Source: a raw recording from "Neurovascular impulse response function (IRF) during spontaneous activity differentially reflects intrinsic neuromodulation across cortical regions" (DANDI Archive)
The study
The authors use widefield imaging of the dorsal cortex of awake, head-fixed mice to ask how spontaneous neuronal activity relates to blood changes, and whether neuromodulators and arousal matter to that relation.

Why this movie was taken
It is one of many resting-state recordings, not chosen for what it shows and possibly uneventful. Female Thy1-jRGECO1a mouse with EEG electrodes and windows over both hemispheres, anterior up; no stimulus. Left: neuronal calcium (jRGECO1a). Middle: norepinephrine (GRAB-NE). Right: total haemoglobin (blood volume, from reflectance). All show the same field as change from each pixel's clip median; brighter is more. Black surround is outside the exposed cortex. Excerpt of 54 s, 181 frames, 0.3 s apart; in the middle and right panels every second frame is interpolated. Fluorescence was corrected for haemoglobin absorption, but vessel artefacts can remain; motion and bleaching were not corrected. Single cells are not resolved. Ranges: calcium -6.5 to +13.8% dF/F, GRAB -4.8 to +3.6% dF/F, haemoglobin -2.0 to +3.5 uM. No scale. Pupil, recorded separately, goes from 29 to 21% of eye diameter (recording median 33); body movement stays near its median.

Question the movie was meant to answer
How do calcium, norepinephrine and blood volume vary over space and time at rest, and are they related?

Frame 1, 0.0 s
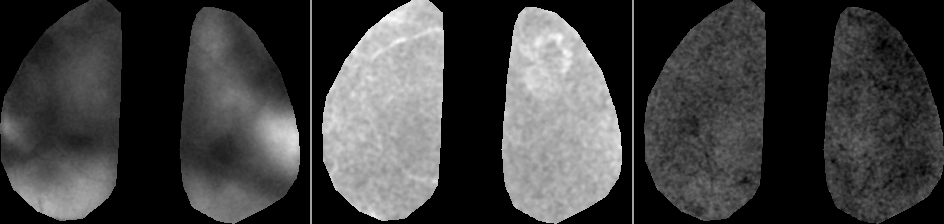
The dorsal cortex of an awake mouse is resting, and its excitatory neurons, its noradrenergic input and its blood supply are read out together. Thy1-driven jRGECO1a reports calcium in populations of pyramidal neurons and their processes. GRAB-NE reports extracellular norepinephrine, released by widely branching locus coeruleus axons. Haemoglobin absorption reports blood volume, set largely by arteriolar diameter. In other work, local activity dilates arterioles over about a second or two, whereas norepinephrine, rising with arousal and pupil size, can constrict them. The recording asks how these influences combine without a stimulus.

At this moment neuronal activity is regional: calcium is raised in posterior, probably visual, cortex of both hemispheres and in a lateral, probably somatosensory, patch that is strong on one side and faint on the other. This partial mirror symmetry suits callosal or shared thalamic coupling. Norepinephrine is nearly uniform and modestly above its clip median, as expected of diffuse release; the thin lines and anterior ring are probably vessel or surface artefacts. Blood volume is slightly below its median, with no clear counterpart to the calcium patches. High norepinephrine with low blood volume would fit vasoconstrictive tone, but one frame cannot show this, and uncorrected bleaching could raise early GRAB-NE.

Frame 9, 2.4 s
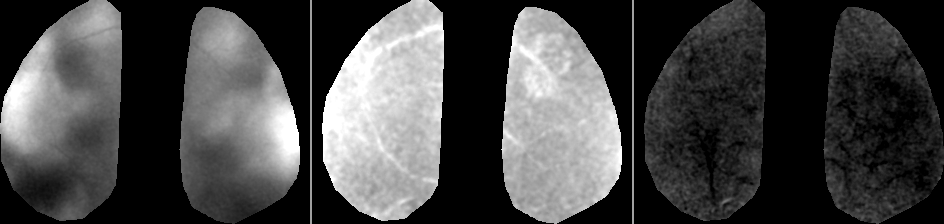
Pyramidal populations are taking turns rather than holding one active region. Calcium moves from posterior cortex to central, then frontolateral, then medial and posterior areas, each for a few tenths of a second, before both lateral, probably somatosensory, territories light up strongly by 2.4 s while posterior cortex falls quiet. The near mirror symmetry, now including the side that was faint, strengthens the case for callosal or shared thalamic drive.

Norepinephrine dips across both hemispheres around 1.2 s, then rises by about 2% to a broad peak at 1.8 s, so bleaching cannot explain this rise. Blood volume does roughly the opposite, edging up by 1.2 s and falling nearly everywhere to a low at 2.4 s, with no patch matching the calcium. Blood volume turning last fits noradrenergic constriction, but the two differ by only one measured sample (0.6 s), quicker than arterioles would probably follow release. Vessel lines switching from dark to bright in GRAB-NE suggest residual absorption or motion contributes. Any dilation from the lateral burst would come later.

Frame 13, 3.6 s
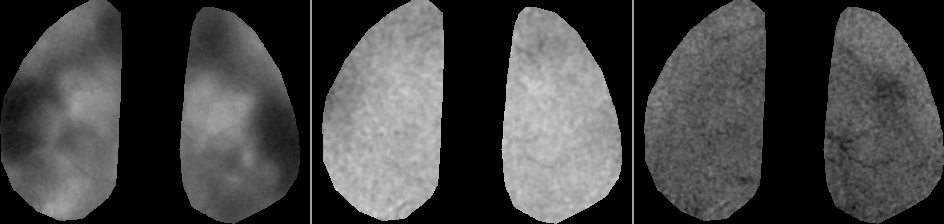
The lateral, probably somatosensory, populations fall silent within about half a second, so their burst was a brief synchronous volley that probably ended through inhibition and loss of drive. Calcium decay in the indicator may lag the end of firing. Activity then regroups: a medial patch in one hemisphere at 3.0 s, small frontal and parietal foci in both at 3.3 s, and by 3.6 s a nearly mirrored central-medial territory, while lateral cortex drops below its surroundings. The foci at 3.0 s were not all paired, so bilateral coupling is strong but not obligatory.

Blood volume recovers first in lateral and frontal cortex of both hemispheres: by 3.0 s the lateral territories that had just burst regain about 1 uM while central and posterior cortex stays low. That suits early functional dilation, although frontal cortex shares it; the recovery becomes uniform by 3.6 s. Norepinephrine is not simply easing meanwhile. At 3.0 s GRAB-NE drops in lateral and frontal cortex but rises further in central and posterior cortex, so its average stays high while blood volume already recovers, and it falls everywhere only by 3.6 s. A release from constriction therefore cannot have started the average recovery. The local mirroring, lateral against central, could be local release or residual absorption.

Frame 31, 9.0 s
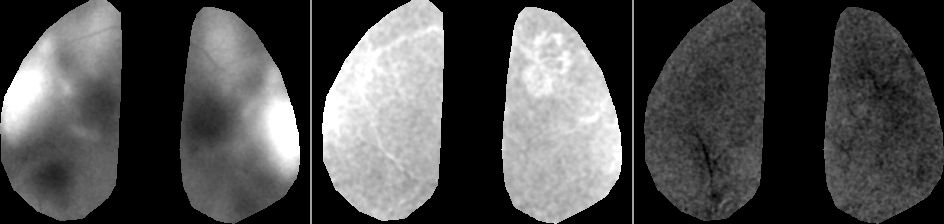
Blood volume now shows regional structure that follows neuronal activity. After central-medial pyramidal populations fire at 3.6 s, branching surface vessels, probably arterioles, brighten there by about 4.2 s, strongly in one hemisphere and faintly in the other. A strong bilateral volley runs through parietal and then posterolateral cortex at 3.9-4.2 s, most intense in the same hemisphere, and vessels there brighten by 4.8-5.4 s. Central-medial populations reactivate at 6.3 s and an intense bilateral posterior volley follows at 6.6 s. The central vessels brighten again by 7.2 s, but posterior blood volume gains only about 0.4-0.6 uM by 7.8 s. Delays of 0.6-1.2 s suit functional dilation, yet its size does not track the calcium. The lateral burst at 5.4 s leaves no rise.

Norepinephrine is lower at 4.8-6.0 s, rises in lateral cortex from about 7.5 s, and surges across the cortex at 9.0 s, when both lateral territories fire intensely. Blood volume has already reached its low at 8.4 s, before that surge, so the surge cannot have caused the fall; the earlier lateral rise could contribute. The GRAB-NE lines, brightest over straight frontal and lateral vessels, leave residual absorption possible.

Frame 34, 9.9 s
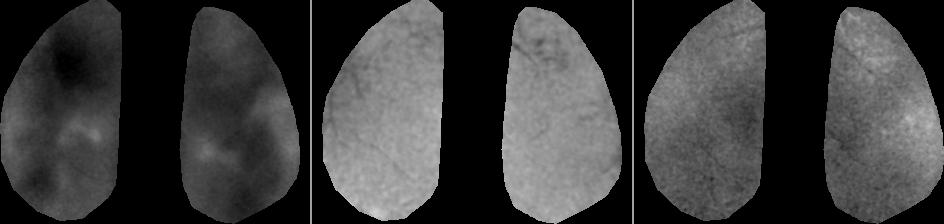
The lateral, probably somatosensory, populations fire two synchronous bilateral volleys about 0.6 s apart. They are nearly silent at 9.3 s, burst again at 9.6 s together with medial frontal cortex, and quieten by 9.9 s. Frontal activity then drops deeply, more in one hemisphere, while small mirrored central foci remain. Recurrent excitation cut short by inhibition, or rhythmic thalamic drive, could produce this on-off pattern.

Blood volume recovers fastest in the lateral territories by 9.6 s, and in frontal cortex, while central-medial cortex lags. This bilateral match to the 9.0 s volley suggests early functional dilation, although interpolation blurs the timing.

Norepinephrine falls broadly and loses its lateral excess. Lateral GRAB-NE drops by about 3% between the two volleys' peaks although both are equally intense, arguing against simple calcium crosstalk. The fall is steepest in lateral and frontal cortex, exactly where blood volume rises. Release from noradrenergic constriction could produce that match, but GRAB-NE vessels turning from bright to dark as haemoglobin rises strengthen the case for residual absorption.

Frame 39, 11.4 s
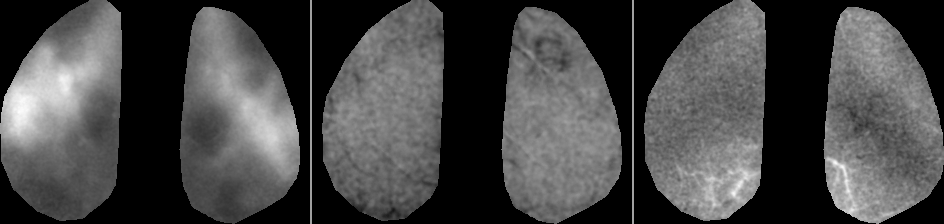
Posterior cortex now gives the clearest sequence yet of neuronal activity followed by a local blood response. At 10.2 s, pyramidal populations in probable visual and neighbouring medial cortex fire an intense bilateral volley, largely over by 10.5 s. Surface vessels in the same territory, probably arterioles, start to brighten by 10.8 s and stand out in both hemispheres by 11.4 s, after the neurons have quietened. This delay of about 0.6-1.2 s suits functional dilation. A lateral vessel in one hemisphere also brightens at 10.2 s, after the lateral volleys, then fades.

Neuronal activity meanwhile moves to mirrored frontal and lateral foci, then a broad frontolateral band at 11.4 s, too recent to judge its blood response.

Norepinephrine drifts lower overall but not evenly. GRAB-NE falls by up to 2.5% in posterior cortex just as blood volume rises there, and partly recovers in lateral cortex as blood volume falls there, so the opposition is local as well as global. Only central cortex breaks it, where both fall slightly. Local withdrawal of norepinephrine could permit the posterior dilation, but a dip that follows a calcium volley with the timing of the blood response, like the dark GRAB-NE vessels, is also what residual absorption would give.

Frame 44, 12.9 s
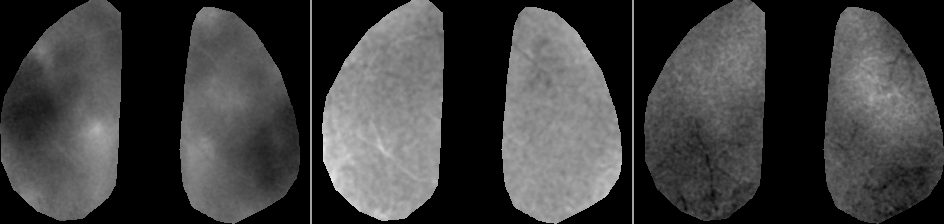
Posterior cortex ends its dilation and blood volume there swings below the clip median. The vessels that answered the 10.2 s volley fade by 12.0 s and several posterior branches turn dark by 12.6 s. Local pyramidal populations are also quiet, deeply so in parts at 11.7-12.0 s, so loss of drive could explain the return. Norepinephrine rises meanwhile, from about 12.3 s, first in posterior and lateral cortex of one hemisphere, then widely by 12.9 s, so noradrenergic constriction may deepen the fall. However, a GRAB-NE vessel brightens in this posterior area as haemoglobin drops, so residual absorption could mimic part of this opposition.

The frontolateral band collapses within about 0.3 s to narrow mirrored strips, then activity passes through central-frontal foci at 12.3 s to medial patches as lateral cortex falls silent. Blood volume stays relatively higher frontally and by 12.9 s rises in one hemisphere's central-frontal cortex, active at 12.3-12.6 s. This suits local dilation persisting despite rising norepinephrine, but the other hemisphere's stronger focus gains no comparable response.

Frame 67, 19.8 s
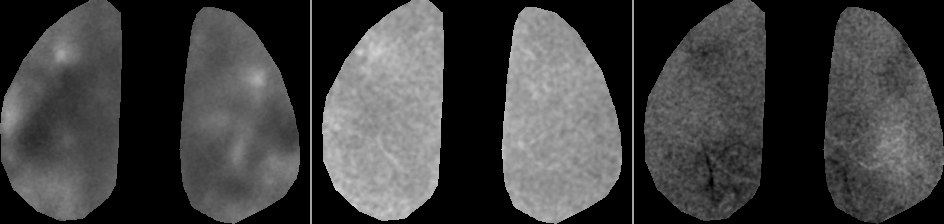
Noradrenergic tone makes a slow, cortex-wide excursion while pyramidal activity keeps switching regions. Norepinephrine climbs from a low at 13.8 s, is clearly raised by 15.0 s, peaks in both hemispheres at 16.8 s and falls back by 19.8 s. Blood volume reaches its lowest level at 17.4 s, about 0.6 s after that peak and especially in one hemisphere, although lateral populations fire bilaterally at 16.8 s. This slower opposition, with norepinephrine first, favours noradrenergic constriction over lost neuronal drive, although residual absorption could contribute. The bright frontal GRAB-NE ring is probably a surface artefact, since it recurs in one place.

Local dilation appears to survive on this background. After mirrored frontal foci fire at 13.8-14.1 s, frontolateral blood volume stays relatively high at 15.3 s, again mainly in one hemisphere. Both lateral, probably somatosensory, territories burst at 18.6 s as frontal cortex falls silent. By 19.2 s lateral and parietal blood volume rises on both sides, by about 1.7 uM in one parietal area and 1.0 uM in the other, then persists to 19.8 s only on the stronger side. Norepinephrine does not fall between 18.6 and 19.2 s, so relief from constriction did not release this response; it looks like functional dilation, paired but unequal.

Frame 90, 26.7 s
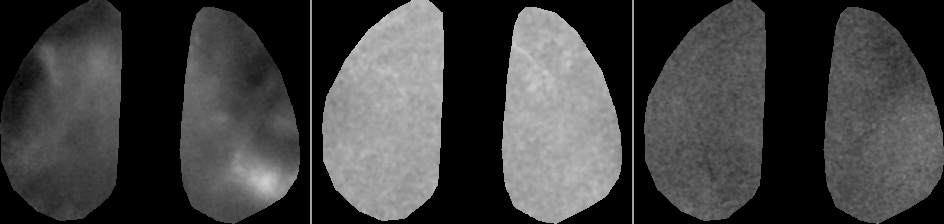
A norepinephrine surge and local neurovascular coupling appear to shape blood volume together. An intense bilateral lateral volley at 20.4 s is followed by only a small rise. Norepinephrine climbs from a low at 21.0 s to a cortex-wide high at 22.8-23.4 s, then drops by 24.0 s. Blood volume reaches its low at 22.8 s, frontal cortex included, which again suits noradrenergic constriction. Yet frontolateral cortex recovers by 23.4 s, about 1.2 s after mirrored populations fired there at 22.2 s, while norepinephrine is still near its peak and central cortex stays low, so local dilation can proceed against high tone.

Lateral and parietal populations fire at 22.5-22.8 s, more strongly in one hemisphere. Parietal blood volume there recovers by 23.4 s and branching vessels stand out by 24.0 s, faintly matched on the other side. The recovery starts before norepinephrine falls, so it is probably functional dilation, then helped as tone drops. The intense bilateral lateral volley at 25.5 s leaves only small rises by 26.7 s, when those populations are quiet and one posterolateral area is active. Burst size alone therefore does not predict dilation.

The GRAB-NE ring strengthens again here. Haemoglobin shows no ring in that place, so it is not a vessel; a surface reflection that upsets the absorption correction is more likely.

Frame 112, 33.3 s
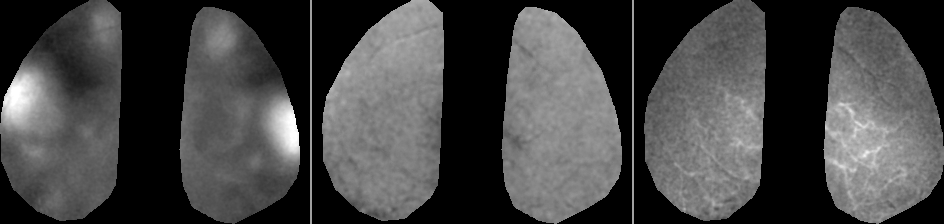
Local dilation divides the cortex, with noradrenergic constriction probable but less certain. Central-frontal pyramidal populations activate at 27.6-27.9 s, more in one hemisphere, and at 28.5 s more in the other. By 28.8 s surface vessels there brighten in both, while posterior vessels, where neurons had been quiet, stay dark. Norepinephrine is still high at 28.8 s, especially posterolaterally in one hemisphere, then falls broadly by 29.4 s as the blood response spreads to central cortex.

The interval's largest event is a bilateral volley at 32.4 s, intense in posterior and medial cortex and stronger in one hemisphere, with lesser volleys at 31.8 and 33.0 s. By 33.0-33.3 s medial and posterior vessels brighten on both sides, more strongly opposite the stronger calcium. A delay of about 0.6-1.2 s suits functional dilation, yet response size does not simply track calcium.

Lateral populations burst bilaterally at 30.0 s and again at 30.6-30.9 s. Lateral blood volume rises on both sides at 30.6 s, by about 0.2 and 0.6 uM, small beside the posterior responses; the 33.3 s burst is too recent to judge. GRAB-NE shows no lateral excess at 30.0 or 33.3 s, again arguing against calcium crosstalk. Frontal GRAB-NE rising at 31.8-32.1 s as haemoglobin falls there may be local release or residual absorption.

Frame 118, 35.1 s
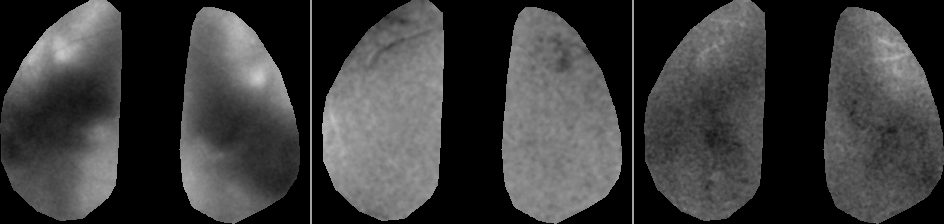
The dilating territory switches from posterior to frontal cortex, following a handover in pyramidal activity. The lateral volley ends by 33.6 s as compact, mirrored frontolateral populations fire and stay raised through 34.2 s, while much of central and posterior cortex is quiet. The medial and posterior vessels fade from 33.9 s, and blood volume there falls below its median by 34.8 s. By 35.1 s frontolateral vessels brighten, strongly in one hemisphere and faintly in the other. A lag of about 1.2-1.5 s suits functional dilation; the same populations' renewed firing at 34.8 s is probably too recent to be the main cause. Lateral cortex gains no clear rise 1.8 s after its 33.3 s burst, again showing that strong calcium does not ensure dilation.

GRAB-NE rises modestly over central and posterior cortex as blood volume falls, consistent with noradrenergic constriction, but loss of local drive could also explain it. Dark GRAB-NE vessels and patches lie posteriorly at 33.6 s and frontally by 35.1 s, following the haemoglobin rise, so residual absorption probably contributes.

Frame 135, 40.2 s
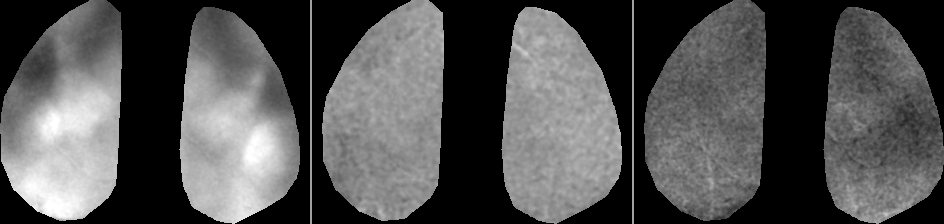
Dilation passes from frontal to posterior and then lateral cortex, about a second behind pyramidal activity. Frontolateral vessels brighten further at 36.0 s, then fade. An intense volley at 35.7 s, in both lateral and parietal territories and in posterior cortex mainly of one hemisphere, is followed by posterior vessels that are faint at 36.0 s and clear by 36.6-36.9 s, more in that hemisphere. Both lateral territories fire again at 36.3 and 36.6 s, and lateral blood volume climbs by about 1.2 uM on both sides to 37.2 s. This is a clear, paired lateral response, as expected of functional dilation. Central and posterior neurons fall deeply quiet by 37.5-37.8 s while frontal cortex fires bilaterally, and by 38.4 s central and posterior blood volume drops but frontal cortex is relatively spared.

Norepinephrine falls most in lateral cortex, by about 4% in one hemisphere and less than half that in the other, between 36.0 and 37.2 s, then recovers by 39.0 s. Because the paired blood responses are equal, this lopsided fall does not set their size. Dark GRAB-NE vessels follow the haemoglobin rise from frontal to posterior and lateral cortex, supporting residual absorption.

Parietal, posterior and lateral populations fire in both hemispheres from 39.6 s and most intensely at 40.2 s. Posterior vessels are just brightening, but it is too early to judge the full response.

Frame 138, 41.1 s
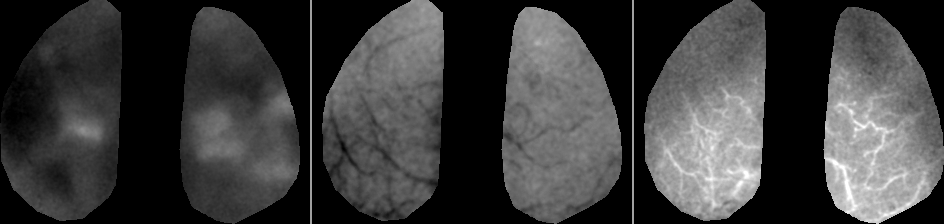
Posterior and central cortex dilates in both hemispheres, in the clearest match so far between where pyramidal neurons fired and where blood volume rises. The intense 40.2 s volley subsides unevenly at 40.5 s, and a second broad bilateral volley follows at 40.8 s. By then, branching surface vessels, probably arterioles, are already bright, and they strengthen by 41.1 s, after most firing has collapsed to mirrored central-medial foci. A lag of about 0.6-1.2 s suits functional dilation driven by the first volley and the firing that built up just before it; the second is too recent, although interpolation blurs the timing. Frontal cortex, where calcium was low, keeps low blood volume, so the response is regional rather than a global pressure change.

GRAB-NE falls posteriorly, mostly in one hemisphere, while dilation is equally strong in both. Falling noradrenergic tone may assist but does not set the pattern. The dark GRAB-NE vessels only partly match the bright haemoglobin branches, and many are straighter, midline-directed vessels, probably veins, so residual absorption probably contributes and motion may too.

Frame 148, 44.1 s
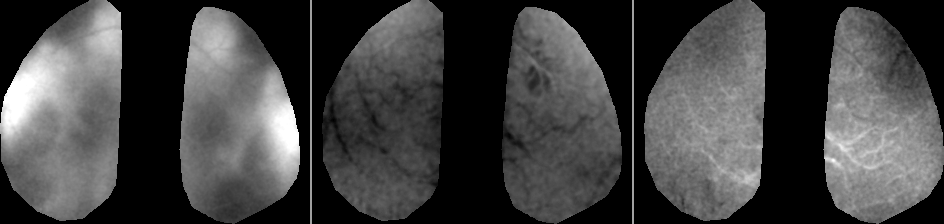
Central and posterior cortex prolongs its dilation, then releases it, as the pyramidal drive stops. Two more broad bilateral central-posterior volleys fire at 41.4 and 42.0 s, sparing frontal cortex, with a brief mirrored lateral volley between them. With those at 40.2 and 40.8 s they form a train spaced about 0.6 s apart, although a faster rhythm would be hidden by the 0.3 s sampling. Central and posterior blood volume is near its maximum from 41.4 s and peaks around 42.6 s, when calcium is low almost everywhere; the background between vessels rises too, probably as smaller vessels fill. The response fades from 43.2 s, outlasting in the posteromedial vessels. The volleys probably summed to sustain it.

Norepinephrine falls broadly from 41.1 to 42.6 s, first posteriorly, and stays low at 44.1 s. The low tone may have permitted the large dilation, but blood volume returns without a norepinephrine rebound, so constriction is not needed to end it. This persistence also argues that residual absorption cannot explain the whole norepinephrine fall.

Both lateral, probably somatosensory, territories fire at 43.2-43.5 s, pause at 43.8 s and burst intensely at 44.1 s with medial frontal cortex; their blood response to this last burst is still to come.

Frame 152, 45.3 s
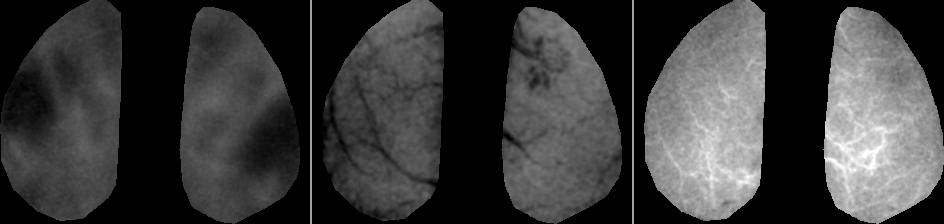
Cortex starts a second dilation after pyramidal activity flips abruptly between networks. The lateral and medial frontal populations stop by 44.4 s, then an intense bilateral central-posterior volley fires at 44.7 s while lateral and frontal cortex stays quiet. It shrinks to mirrored central foci by 45.0 s and is nearly gone by 45.3 s, with lateral calcium deeply low, perhaps through inhibition or lost drive.

Two blood responses overlap. Frontal and lateral blood volume rises in both hemispheres to a crest at 45.0 s, about 0.9 s after those territories fired together at 44.1 s, which suits functional dilation to that burst. Central and posterior vessels begin to strengthen around 45.0 s and stand out on both sides by 45.3 s, still rising, a lag of roughly 0.3-0.6 s from the 44.7 s volley given interpolation. Because the regions respond in the order they fired, this is not simply a global relaxation.

Norepinephrine stays low, so weak constrictive tone may permit this rise without timing it. The dark frontal GRAB-NE vessels have no equally bright haemoglobin counterpart, so residual absorption alone does not explain them; motion may contribute.

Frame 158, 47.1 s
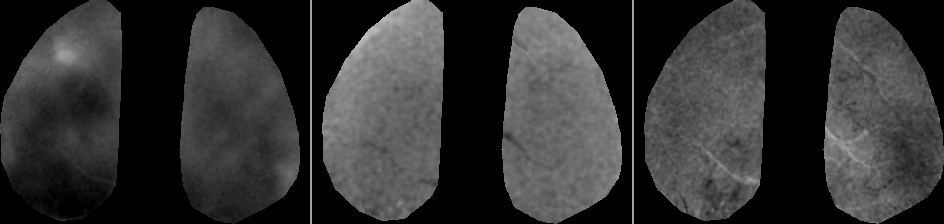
Cortical dilation peaks and then collapses, with the norepinephrine rebound coming afterwards over most of the cortex. Posterior vessels reach their brightest in both hemispheres at 45.6 s, about 0.9 s after the 44.7 s volley, matching the earlier coupling delay. By 46.2 s blood volume has lost about a third to a half of its rise in central and posterior cortex, where GRAB-NE is still falling; by 46.8 s it is back near the clip median with norepinephrine still low. GRAB-NE rises at the frontolateral edge from 45.6 s and over nearly the whole cortex only by 47.1 s. Lost posterior drive therefore probably starts the collapse. Noradrenergic constriction can contribute frontolaterally, where the two change together, and later elsewhere. Dark GRAB-NE vessels fade as haemoglobin falls, so absorption remains possible.

Frontolateral activity at 45.9 s, stronger in one hemisphere, gives way to a bilateral lateral volley at 46.2 s, then broader frontal activity and small foci. Yet one lateral territory has especially low blood volume by 46.8-47.1 s, so firing there did not prevent the fall. GRAB-NE shows no matching local excess, so absorption alone cannot link the two.

Fine branching vessels, probably arterioles, fade before straighter midline-directed ones; the latter may be veins emptying later.

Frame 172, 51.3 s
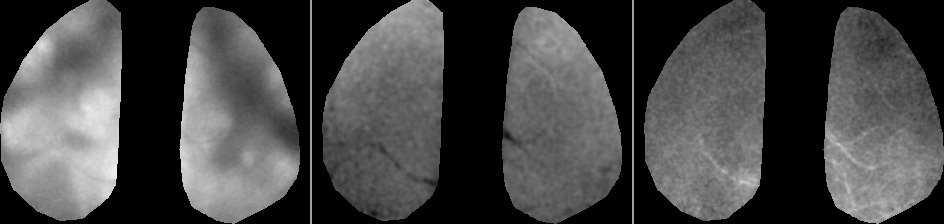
Lateral cortex dilates in both hemispheres after its own pyramidal volley, as noradrenergic tone falls. The lateral, probably somatosensory, populations fire strongly at 47.7-48.0 s, while norepinephrine has climbed back close to its clip median and blood volume is low. They are largely silent by 48.6 s, when lateral blood volume has risen by roughly 1 uM on both sides, and branches reach into lateral cortex of one hemisphere by 49.2 s. A lag of roughly 0.6-1.5 s suits functional dilation. The rise also spreads centrally and posteriorly, so relief from constriction probably contributes. GRAB-NE falls most in the lateral cortex of the hemisphere with less conspicuous bright haemoglobin branches, and its vessels darken most there, so absorption alone fits poorly; motion may add.

Norepinephrine then recovers mainly frontally by 50.7 s, where blood volume falls despite mirrored frontolateral firing at 49.8 s; constriction may outweigh that drive. Posterior cortex keeps lower norepinephrine and higher blood volume. At 51.3 s, lateral, central and posterior populations fire intensely together; their main blood response is probably still to come.

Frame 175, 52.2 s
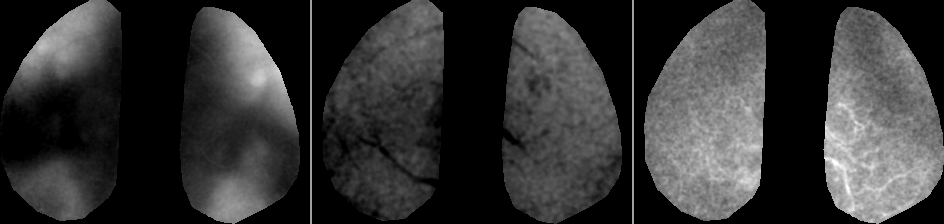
Central and posterior cortex dilates in both hemispheres, the response expected from the 51.3 s volley, as noradrenergic tone falls. Blood volume strengthens there by 51.9 s and further by 52.2 s, with branching vessels, probably arterioles, conspicuous in one hemisphere and a more diffuse rise in the other. The 0.6-0.9 s lag suits functional dilation. The rise extends laterally too, while frontal cortex lags, so it is not simply a global release from constriction.

Pyramidal populations fire in succession: paired lateral territories at 51.6 s, then medial and central cortex at 51.9 s, stronger in one hemisphere. By 52.2 s central and lateral calcium collapses, most deeply in one hemisphere, probably through lost recurrent drive and inhibition, while mirrored frontolateral and posterior populations are active.

Norepinephrine falls in both hemispheres, lowest across lateral, central and posterior cortex of the hemisphere whose calcium collapses most, and least frontally. That is the hemisphere with the weaker blood response, so lower tone does not simply give more dilation. There, a straight posterior GRAB-NE vessel, probably a vein, darkens as its bright haemoglobin counterpart fades, so uncorrected blood-volume absorption alone cannot explain it; motion or oxygenation may contribute.

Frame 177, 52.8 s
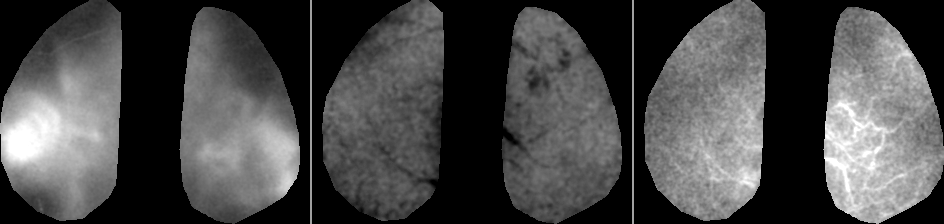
The two hemispheres' blood responses diverge although their pyramidal activity stays largely paired. Frontolateral populations remain active at 52.5 s as mirrored central-medial foci appear. By 52.8 s frontal calcium falls and both lateral territories fire, far more intensely in the hemisphere that was most deeply silent at 52.2 s; recovery from inhibition may favour this rebound.

In the other hemisphere, central branching vessels, probably arterioles, brighten strongly, gaining about 1 uM some 0.9 s after its medial and central firing at 51.9 s. Frontolateral vessels follow the activity there at 52.2 s. Both suit functional dilation. In the first hemisphere, central and posterior blood volume rises only by about 0.3 uM and lateral blood volume eases, probably as lateral drive had lapsed; its new volley is too recent to have caused this.

Norepinephrine recovers in both hemispheres, by about 1-2% in the first and less in the other, while blood volume keeps rising nearly everywhere, so their opposition lapses except in the first hemisphere's lateral cortex, where constriction may contribute. Opposite, dark frontal GRAB-NE spots do not align with the brightening haemoglobin vessels, so blood-volume absorption does not explain them.

